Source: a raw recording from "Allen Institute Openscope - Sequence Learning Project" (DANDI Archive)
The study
Head-fixed mice passively watch three 2 s greyscale natural movie clips (A, B, C) while two-photon microscopy images several visual cortical areas, before, during and after training on the fixed sequence A-B-C. It asks whether cortical neurons come to predict a learned sequence, and whether this is common to several areas.

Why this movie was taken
One of many recordings, not chosen for its content. It is a random-order session (clips and grey screen) after 3 recorded training sessions, 17 min in. Awake female mouse 687158, 132 days, Cux2-CreERT2;Camk2a-tTA;Ai93; lateromedial visual cortex (LM), 251 µm deep. GCaMP6f in upper-layer excitatory neurons brightens when a cell fires. Left: fluorescence, fixed contrast. Right: same field as dF/F against each pixel's clip median, 0% black to +88% white; flickering speckle is noise, and steady brightness does not show. 142 frames, about 0.42 s apart (4 raw frames averaged), 0-59.32 s; 1.17 µm pixels; smoothed, motion-corrected by the authors; may be rotated or mirrored. Stimuli change every 2 s: A -1.2, C 0.8, C 2.8, A 4.8, A 6.8, C 8.8, B 10.8, grey 12.8, C 14.8, A 16.8, 18.8, 20.8, grey 22.8, 24.8, A 26.8, 28.8, 30.8, B 32.9, grey 34.9, A 36.9, C 38.9, 40.9, A 42.9, grey 44.9, C 46.9, B 48.9, A 50.9, C 52.9, B 54.9, C 56.9, grey 58.9 s. Running 0 cm/s, except 1-2 at about 30-42 s and 1 in the last 3 s.

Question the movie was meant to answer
Which cells change brightness, when, and is there any relation to the clips, grey screen or running?

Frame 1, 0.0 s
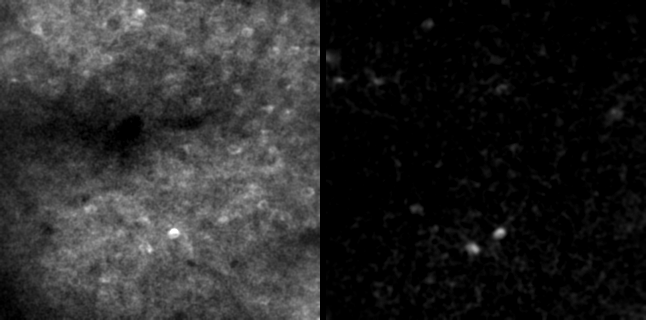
Upper-layer excitatory neurons of LM, a higher visual area, are reporting their spiking here through GCaMP6f. LM normally receives visual drive from primary visual cortex and other inputs; each neuron combines this with recurrent and feedback input, while local inhibition usually keeps firing sparse. Spikes let calcium in, and GCaMP6f brightens quickly and then fades over several hundred milliseconds, so each frame averages over the spikes in a burst. Many somata appear as faint rings because the indicator is largely kept out of the nucleus, and they sit in a haze of labelled dendrites and axons. The dark band crossing the tissue is probably a blood vessel or the shadow of one above.

The clips now come in random order after training on A-B-C, so the movie can show whether cells follow a clip, its omission or running, though one minute gives few repeats.

Clip A has been on for about 1.2 s and the mouse is still. The population is mostly quiet: two somata about 36 µm apart stand well above their own medians, one also the brightest cell in raw fluorescence, while a few others are weakly raised. Both are probably firing or have just fired, but a response to A cannot yet be told from spontaneous activity.

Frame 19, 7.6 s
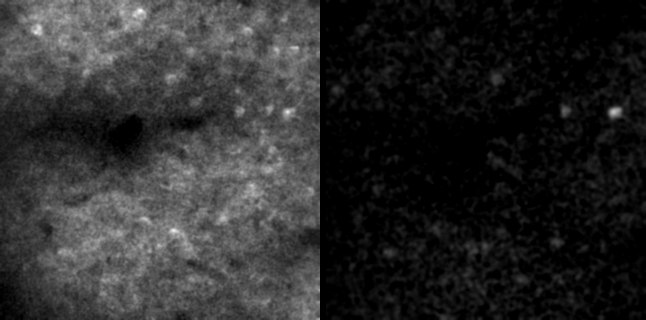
LM's upper-layer neurons fire sparsely, with a few different cells active at each moment, and most events are over within about a second. Both cells noted in A fade by more than half within 0.4 s, while A is still on and a third cell flares. One then stays at its median through C; the other fires again and peaks about 0.5 s into C, so it is not tied to A. Late in that C, two cells at the tissue edge brighten together, but both are dark midway through the repeated C.

Clip A then brings only scattered activity. About 1.1 s in, the first cell of the pair returns nearly to its earlier brightness at the matching phase, a single match; its partner does not. Responses to natural movies can be brief and tied to particular moments of a clip. The neuropil haze sinks about 5% below its median late in the first A and midway through the second C, then recovers, so shared input seems to rise and fall too.

Now, 0.8 s into the second A, one cell beyond the vessel shadow is clearly active, with a neighbour that peaked 0.4 s earlier and is fading. It was faintly raised during A at the start but not late in the A just before, so it is only a candidate. The mouse is still, so running does not explain these events.

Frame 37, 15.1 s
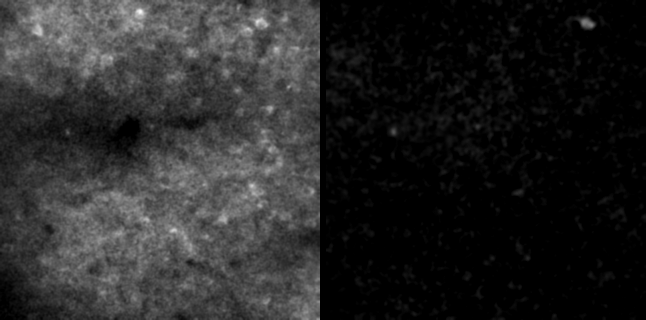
LM's upper-layer neurons swing from near silence to a rich population response and back within a single C, then fall silent in grey, which fits visual drive rising and falling. As A gives way to C, the candidate A cell is already fading, and it is faintly raised again during C, so it looks less specific to A. About 0.5 s into C several somata glow, at 0.9 s almost none does and the neuropil haze sinks about 5% below its median, and by 1.3 s about nine somata are lit within a raised haze. Many axons and dendrites therefore seem to rise and fall together.

B engages a partly different set. A cell near the tissue edge, active at the A-to-C switch and again late in C, climbs to its peak 0.6 s into B, and late in B three or four others take over, one bright enough to show its processes. One of these late-B cells peaks just after grey begins. This turnover probably reflects tuning to particular moments in the clips.

From 0.7 s into grey no cell is clearly raised for over a second and the haze sits about 7% below its median, with no sign of C activity that learned B-to-C order might predict. Soon after C starts, one strong cell fires. The mouse stays still.

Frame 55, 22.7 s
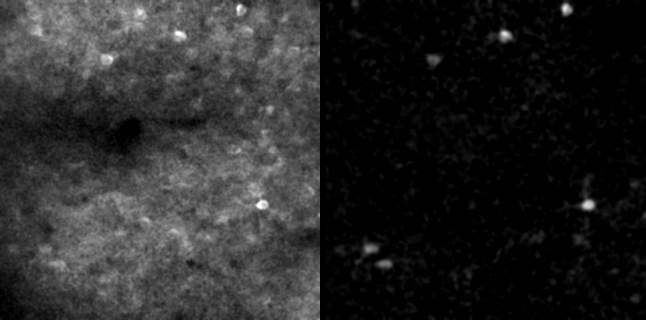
LM's upper-layer neurons become more active during three A clips in a row, with the lead passing from cell to cell. The strong cell from the start of C is dark by late C. About 0.9 s into the first A only a handful are weakly raised, but 1.4 s into the second, seven or so glow clearly. This turnover fits tuning to moments within the clip, though ongoing activity or arousal could contribute; running cannot, since the mouse is still.

One neuron stays raised from the second A's onset into the third, so it spiked repeatedly across the switch. Another is raised near the same phase of the first and third A but not in between, making it a better A candidate, still with only two matches.

Late in the third A, a cell near the tissue edge keeps firing while another flares strongly, calcium lighting its nearby processes too. Grey is just about to begin, so these are late-A events, not grey responses. Repetition has not silenced LM, although unmatched clip phases prevent a test of adaptation.

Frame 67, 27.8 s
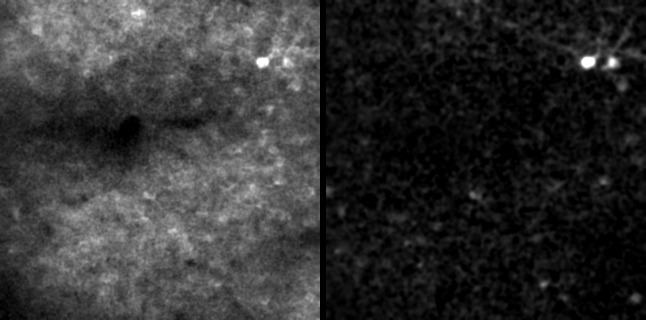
LM's upper-layer neurons quieten when the clips stop, but grey does not switch them off completely. The six or so cells lit late in A are mostly faint or dark 0.8 s into grey, as expected if firing stopped and GCaMP6f decayed. Then one cell fires strongly from late in the first grey into the second and fades slowly, so it probably spiked repeatedly. It is the same neuron that stayed raised from the second A into the third, so it is not tied to one stimulus. A second, near the tissue edge, peaks later. With no image change to explain their timing, these look like ongoing activity.

A cell beside the vessel shadow is already near its peak 1.7 s into the second grey and is fading once A returns, so it began firing before the clip and is no onset response. By 1.0 s into A it is dark, while two neighbouring cells fire intensely, lighting dendrites, and the neuropil rises broadly. One of the two had started by 0.5 s. Renewed visual drive fits, but neither was lit at this phase of the earlier As, so this is no reliable A response. The tissue keeps its position and sharpness, so the haze is more likely neural than a focus change. The mouse is not running.

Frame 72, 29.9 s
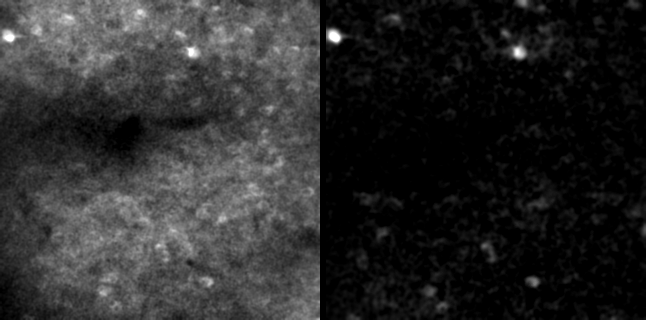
LM's upper-layer neurons keep handing activity from cell to cell through a repeated A, but the sequence does not obviously repeat with the clip. The intense pair fades over about 1 s, its dendrites fastest, as expected if a burst ended and calcium cleared. Now, at nearly the same phase of the next A, both are dark, which argues against their flare being a reliable response to A; adaptation or a change in internal state could also suppress it.

About 1.4 s into the first A, three cells rise briefly, then most activity drops before the switch. By 0.2 s into the second A the neuropil haze has risen by about 6% and a few somata brighten, compatible with onset drive reaching many processes at once; the tissue itself does not move. One edge cell then climbs and stays bright, so it probably fires repeatedly, while ring-shaped cells flare and fade and another cell peaks only now. Slow running starts around this moment, so arousal may soon contribute, but the turnover began earlier.

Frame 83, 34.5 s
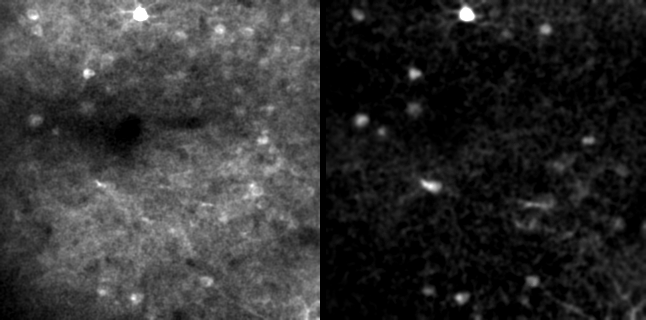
LM's upper-layer neurons reach their richest clip activity so far early in the third A, quieten early in B, then recruit a new group late in B. About 18 somata are lit 0.3 s into A, against nine or so late in the A before, and the mouse has just begun to run slowly, so arousal may add to visual drive. One cell climbs to its peak at the end of the second A and fades over the next second or so. Two or three others near the tissue edge light by that point and stay raised well into the third A, so they probably kept spiking across the switch. By 0.3 s into that A two well-separated somata have also flared; they stay bright to 0.8 s, then largely decay within half a second. One of them is the cell that fired across the earlier grey-to-A switch, but it was silent early in the A between, so it is no reliable onset cell.

Early B leaves little beyond one cell already active in late A and one persistent edge cell. By 1.6 s into B well over ten somata are raised, one with its processes lit. Late B also brought in fresh cells the first time, though these are not shown to be the same cells. Slow running spans the quiet and active phases, so it alone does not set this timing.

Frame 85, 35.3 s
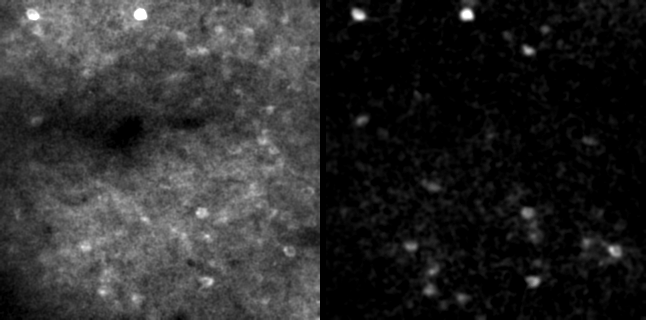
LM's upper-layer neurons swap one active group for another as B gives way to grey, rather than simply going quiet. Several late-B somata fade over about 0.8 s, including an elongated one and one beside the vessel shadow, as expected when firing stops and GCaMP6f decays. The neuropil haze drops too, consistent with the loss of visual drive.

A few new cells are already lit around the switch, so late B may still drive them. Others brighten only about 0.4 s into grey, including a ring-shaped cell. An edge cell that was weak in late B now flares, while its very bright neighbour persists and probably keeps spiking. Activity this soon could be an offset response, ongoing firing or, speculatively, a reaction to C's absence after B; slow running is a further possibility.

One soma appears and vanishes within a frame or so, and the fine processes seen in late B go with the bursts. Events this short are the usual pattern here and the tissue stays in place, so most of this turnover is probably firing, though a slight change of depth in late B cannot be excluded.

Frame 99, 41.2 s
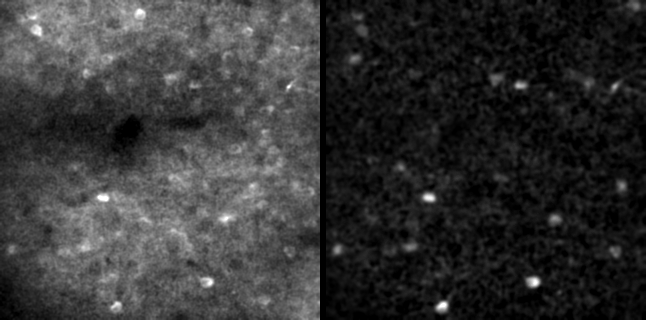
LM's upper-layer neurons do not need a clip to fire vigorously: the richest activity of the movie so far, over 20 somata, comes from 0.9 to 1.7 s into grey, followed by near silence in late A. In grey, a ring-shaped cell and an edge cell that were only moderately raised before become intense, the latter lighting a process, and another soma flares abruptly with its dendrites. Without image changes to drive it, this probably reflects ongoing or arousal-linked activity, since the mouse is running slowly, though a response to C's absence after B remains possible.

Half a second into A, most are fading, while activity passes from one intense cell to a directly adjacent one, about 13 µm away. By 1.8 s none is clearly lit. Slow running spans both states, so it alone cannot explain them.

One soma raised early in grey stays at its median through A, returns by 0.2 s into C and is bright in both Cs. Its timing suggests C, but it was silent in all four earlier Cs and fired 0.6 s into an earlier A and late in B, so the C link is weak. Other cells and a thin process join early in the second C as the haze rises.

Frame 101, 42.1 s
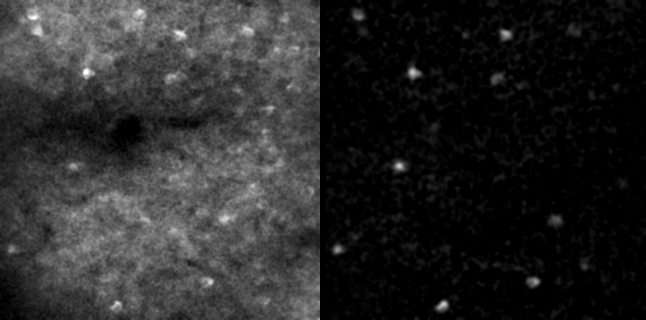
LM's upper-layer neurons replace much of their active group during the first 1.2 s of the repeated C, while overall drive falls. The broad neuropil haze that rose near its onset fades by about 7%, as expected if a shared onset input was brief. A soma below the vessel shadow drops to about a third of its peak within 0.4 s, along with the thin process. The tissue keeps its position and sharpness, so this is best read as a burst that ended, within what GCaMP6f allows.

Other cells follow their own timing. Two strong somata near the tissue edge stay bright and then dim gradually, a smoother decline that fits firing that slows or stops. A third edge cell flares and falls within a second, while a cell just beside the vessel shadow, also lit late in the first C, climbs again. By 1.2 s into C, two previously quiet somata beyond the shadow have switched on. This staggered recruitment fits tuning to successive moments of C, but this one pass cannot separate it from ongoing activity as slow running ends.

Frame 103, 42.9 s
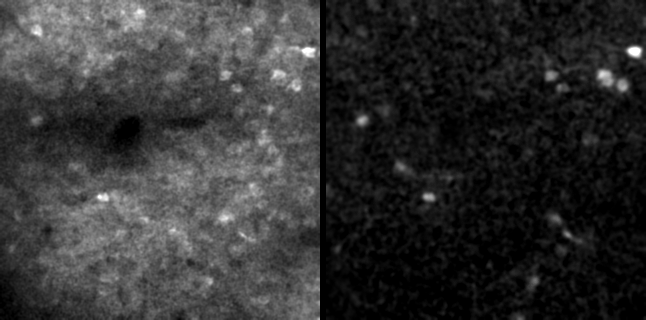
LM's upper-layer neurons turn over almost completely in the last 0.8 s of C, leaving a new, partly clustered group lit just as A is due. Most somata active midway through C drop sharply within about 0.4 s, as if their bursts had ended. Only a few outlast them: one persists before weakening, and another peaks at 1.6 s and then dims.

One cell at the tissue edge is already rising at 1.6 s into C and becomes the brightest by the switch, so its firing began in C. Four or so nearby somata appear only at the switch, along with two others next to and across the vessel shadow. With visual delay and indicator rise time, late C or ongoing activity is likelier than a response to A, though averaging could include its onset.

Thin processes emerge and the neuropil haze climbs by about 6% over these last 0.8 s, so input to many cells probably rises together from late in C. The tissue stays in place and as sharp as usual, which makes a focus change an unlikely source of the turnover.

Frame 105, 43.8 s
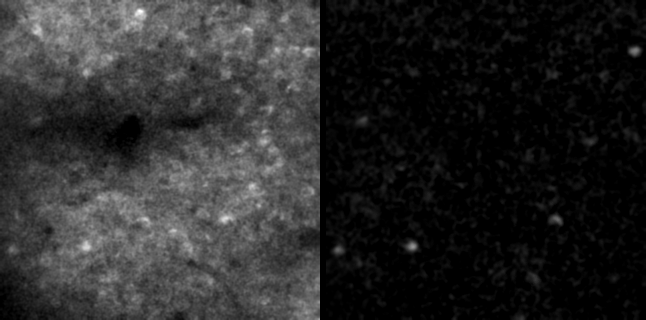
LM's upper-layer neurons quieten over the first 0.9 s of A, as the group lit at the switch stops firing and only a few cells stay active. The bright edge cell dims in steps over about 0.8 s, and two of its clustered neighbours fade to near baseline in the same time, as expected when spiking ends and GCaMP6f decays. The neuropil haze falls with them. That decline supports firing that belonged to late C or A's onset rather than sustained drive by A. A strong soma below the vessel shadow loses more than half its signal within 0.4 s and the fine processes go with it, probably as their bursts end.

About 0.4 s into A, one soma flares and is nearly dark a frame later, probably a brief burst. Two others on the far side of the vessel shadow are also lit. One had faded in C and strengthens again to 0.9 s, the better early-A candidate, though it also fired through the earlier grey. The other has stayed raised since early in C, so A did not start it. Running has stopped, and an accompanying drop in arousal could also lower activity.

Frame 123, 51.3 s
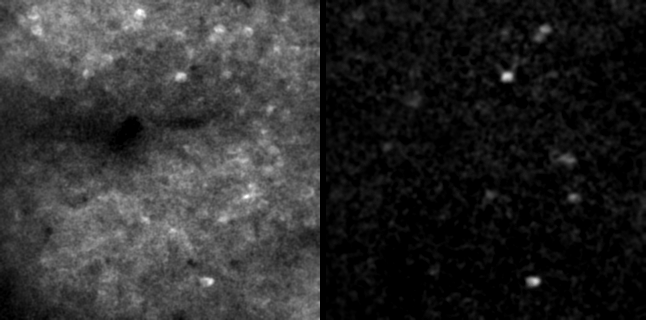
LM's upper-layer neurons return to sparse, cell-by-cell firing with the mouse still, and grey again does not silence them. The bright edge cell first flares again 1.3 s into A, then fades. Around the A-to-grey switch only one soma stays clearly raised, but its neighbour rises 0.5 s into grey and stays near its peak from 1.0 to 1.4 s. It is the ring-shaped cell that fired with similar timing in the previous grey, yet it was silent in the three greys before that, so ongoing firing remains possible. It is nearly back to its median 0.6 s into C.

Early C brings up two nearby cells and a more distant one, all dark by late C. Another soma is already raised in late C and strengthens 1.2 s into B, then largely fades in A. The neuron that was bright in both earlier Cs is silent in this one but flares in B and stays bright into A, so it does not follow C. One edge cell fires 1.6 s into B, as it did in the B before.

B engages few cells until late. Now, 0.4 s into A, a soma is bright with two dendrites lit. It also flared 0.5 s into the A at about 37 s, but at this phase of none of the nine others, and nothing here shows C being expected.

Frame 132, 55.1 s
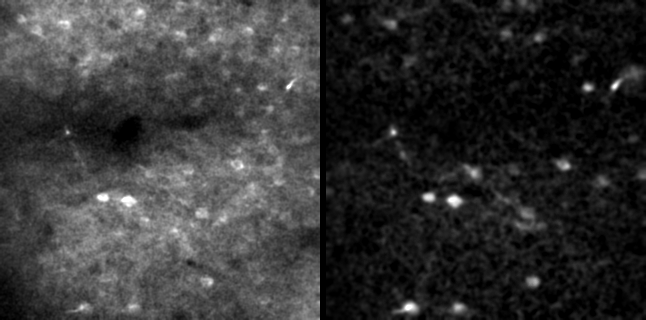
LM's upper-layer neurons run through brief bursts late in A, fall quiet midway through C, then recruit a new group around the switch to B. The dendrite-bearing soma from early A is dark by 1.3 s into that clip, when three other somata are intense. Two of these fade sharply within 0.4 s as cells near the tissue edge light up. This fast turnover fits tuning to moments of A, but one pass cannot show it.

C breaks the trained A-to-B order, yet 1 s in only two somata are strong, so there is no broad surprise response. One of them has been bright since the B before, through all of A and most of C, about 5 s in all. It therefore fired repeatedly across three clips, which points to internal drive rather than image content.

Late in C a soma and a slanting process, probably a dendrite, flare together. By 0.2 s into B, about 18 somata are lit, among them a close pair below the vessel shadow, and the neuropil haze has climbed by about 6% since mid-C. One of the pair was weakly raised throughout C, so B may have boosted existing firing, but this is very early for a B response. Thin processes light up too while the tissue stays in place, so they probably share in the activity.

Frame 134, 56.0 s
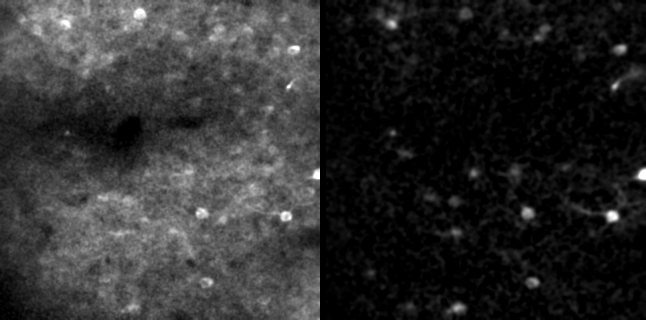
LM's upper-layer neurons pass activity from the group lit at the switch to new cells that rise during the first 1.1 s of B. One of the pair below the vessel shadow collapses almost to its median by 0.6 s into B and the other fades over the following second, so B does not sustain their firing; late-C or ongoing activity now looks likelier than a boost by B. The neuropil haze falls as well, so the shared drive at the switch was brief.

Meanwhile another soma flares at 0.6 s and is faint by 1.1 s, a brief burst, while a weakly raised neighbour brightens and stays lit. A cell at the tissue edge, faint at the switch, becomes intense by 0.6 s and remains so, probably firing repeatedly. By 1.1 s another soma is bright with its dendrite lit. These staggered onsets suit visual drive by successive moments of B, but B engaged few cells at this phase last time, so they may not be reliable responses. Running stays at zero.

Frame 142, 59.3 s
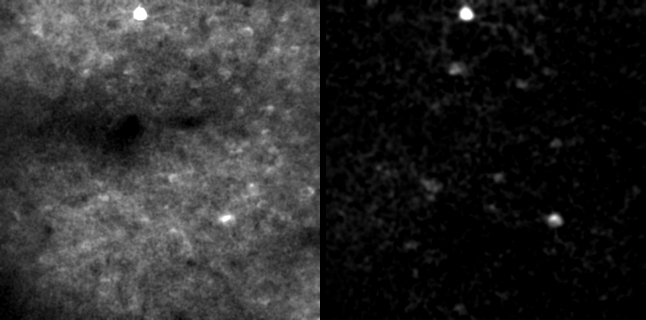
LM's upper-layer neurons keep a large but shrinking group active through B, then fall to sparse firing through C and keep only a couple of cells strongly active into grey. About 18 somata were lit at the start of B and 11 remain at its end. At 1.5 s into B, three edge-side cells are intense, one with a dendrite lit; by 0.3 s into C all are faint, as expected when bursts end. The edge cell that fired late in the last two Bs is raised again, though it was silent in the first B and has also fired in A and C.

C here follows B in the trained order, yet brings only a few cells: a brief one beside the vessel shadow, a cell with a process that peaks at 0.7 s and fades over the rest of C, and one near the tissue edge. No broad response marks the learned transition. By the switch to grey, one soma and a more distant cell are rising, and both strengthen 0.4 s later, so their firing probably began in C. Slow running accompanies the quietening, not a general rise.

Over the minute, B followed by grey gave near silence once, with the mouse still, and vigorous firing once, during slow running, so no consistent omission response appears and running could account for the difference.

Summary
LM's upper-layer excitatory neurons combine visual, recurrent and feedback input, and inhibition probably keeps their firing sparse. GCaMP6f reports that spiking. Over the minute, small, changing groups of cells fired, most for under a second, while a few stayed bright for longer, one for about 5 s across B, A and C (from 49.6 s), probably by spiking repeatedly.

Two somata led during A at 0 s. C went from near silence at 9.7 s to about nine cells and a raised neuropil haze at 10.1 s; grey was near silent by 13.5 s. Three A clips (16.8-22.8 s) passed activity from cell to cell. Single cells fired in grey near 23-26 s, then two neighbours flared with their dendrites lit at 27.8 s.

Slow running (30-42 s) accompanied the richest activity: about 18 somata early in A (31.1 s) and over 20 in grey (near 36 s), before near silence late in A (38.7 s). Sparser firing followed, with another rich group at 55.1 s as B began, and two somata were strong in the final grey.

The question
Partly answered. The clips show most clearly in the shared neuropil haze. In all 11 As sampled at both phases it was lower late than early; in all nine Cs it was lower near 1 s than near 0.5 s; and it averaged 2-3% lower in grey than in clips. Shuffling the stimulus order rarely matched this (about 1 in 100). The same late-A and mid-C dips appear in this mouse's training session five days earlier.

Single cells clearly change brightness at identifiable times, but none is shown to follow one clip: repeats at a matching phase were no commoner than after shuffling. The best leads are an edge cell lit late in three of four Bs and a ring-shaped cell lit 0.5 s into two greys (34.9, 44.9 s) but silent in the three before. No consistent omission or order response appears. Active cells averaged about 11 per frame during the running bout and 5 outside it, but one bout, which also held the 38.7 s silence, cannot prove a running effect; elsewhere the sign of running modulation varies across visual areas [PMC8967903].

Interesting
1. The haze follows the clips when single cells do not. In V1, neuropil responses were more reliable than those of neighbouring somata [PMC5519560], as expected if it sums many axons and dendrites. The changes scale with tissue brightness, unlike stray light from the screen. Confidence is moderate: the effect was not significant in this mouse's next-day session with fast running. Averaging over the whole session would test it.

2. Neighbouring somata sometimes fire together, as at 0.0 s (36 µm apart) and 27.8 s (28 µm), but over the minute pairs 15-40 µm apart were no more correlated than random pairs. Chance is therefore enough. A full session with neuropil subtraction would test this better.

3. One soma below the vessel shadow is raised during C (41.2 s), A (43.8 s) and three greys (44.9 s on, 59.3 s, and faintly in others' wake), so it may follow internal state or broad visual features rather than one clip. Matching it to many clip repeats and pupil size would test this. Fast drops, as at 42.1 s, look like bursts ending: the tissue stayed within about 0.3 µm sideways, though a small change in depth is harder to exclude.

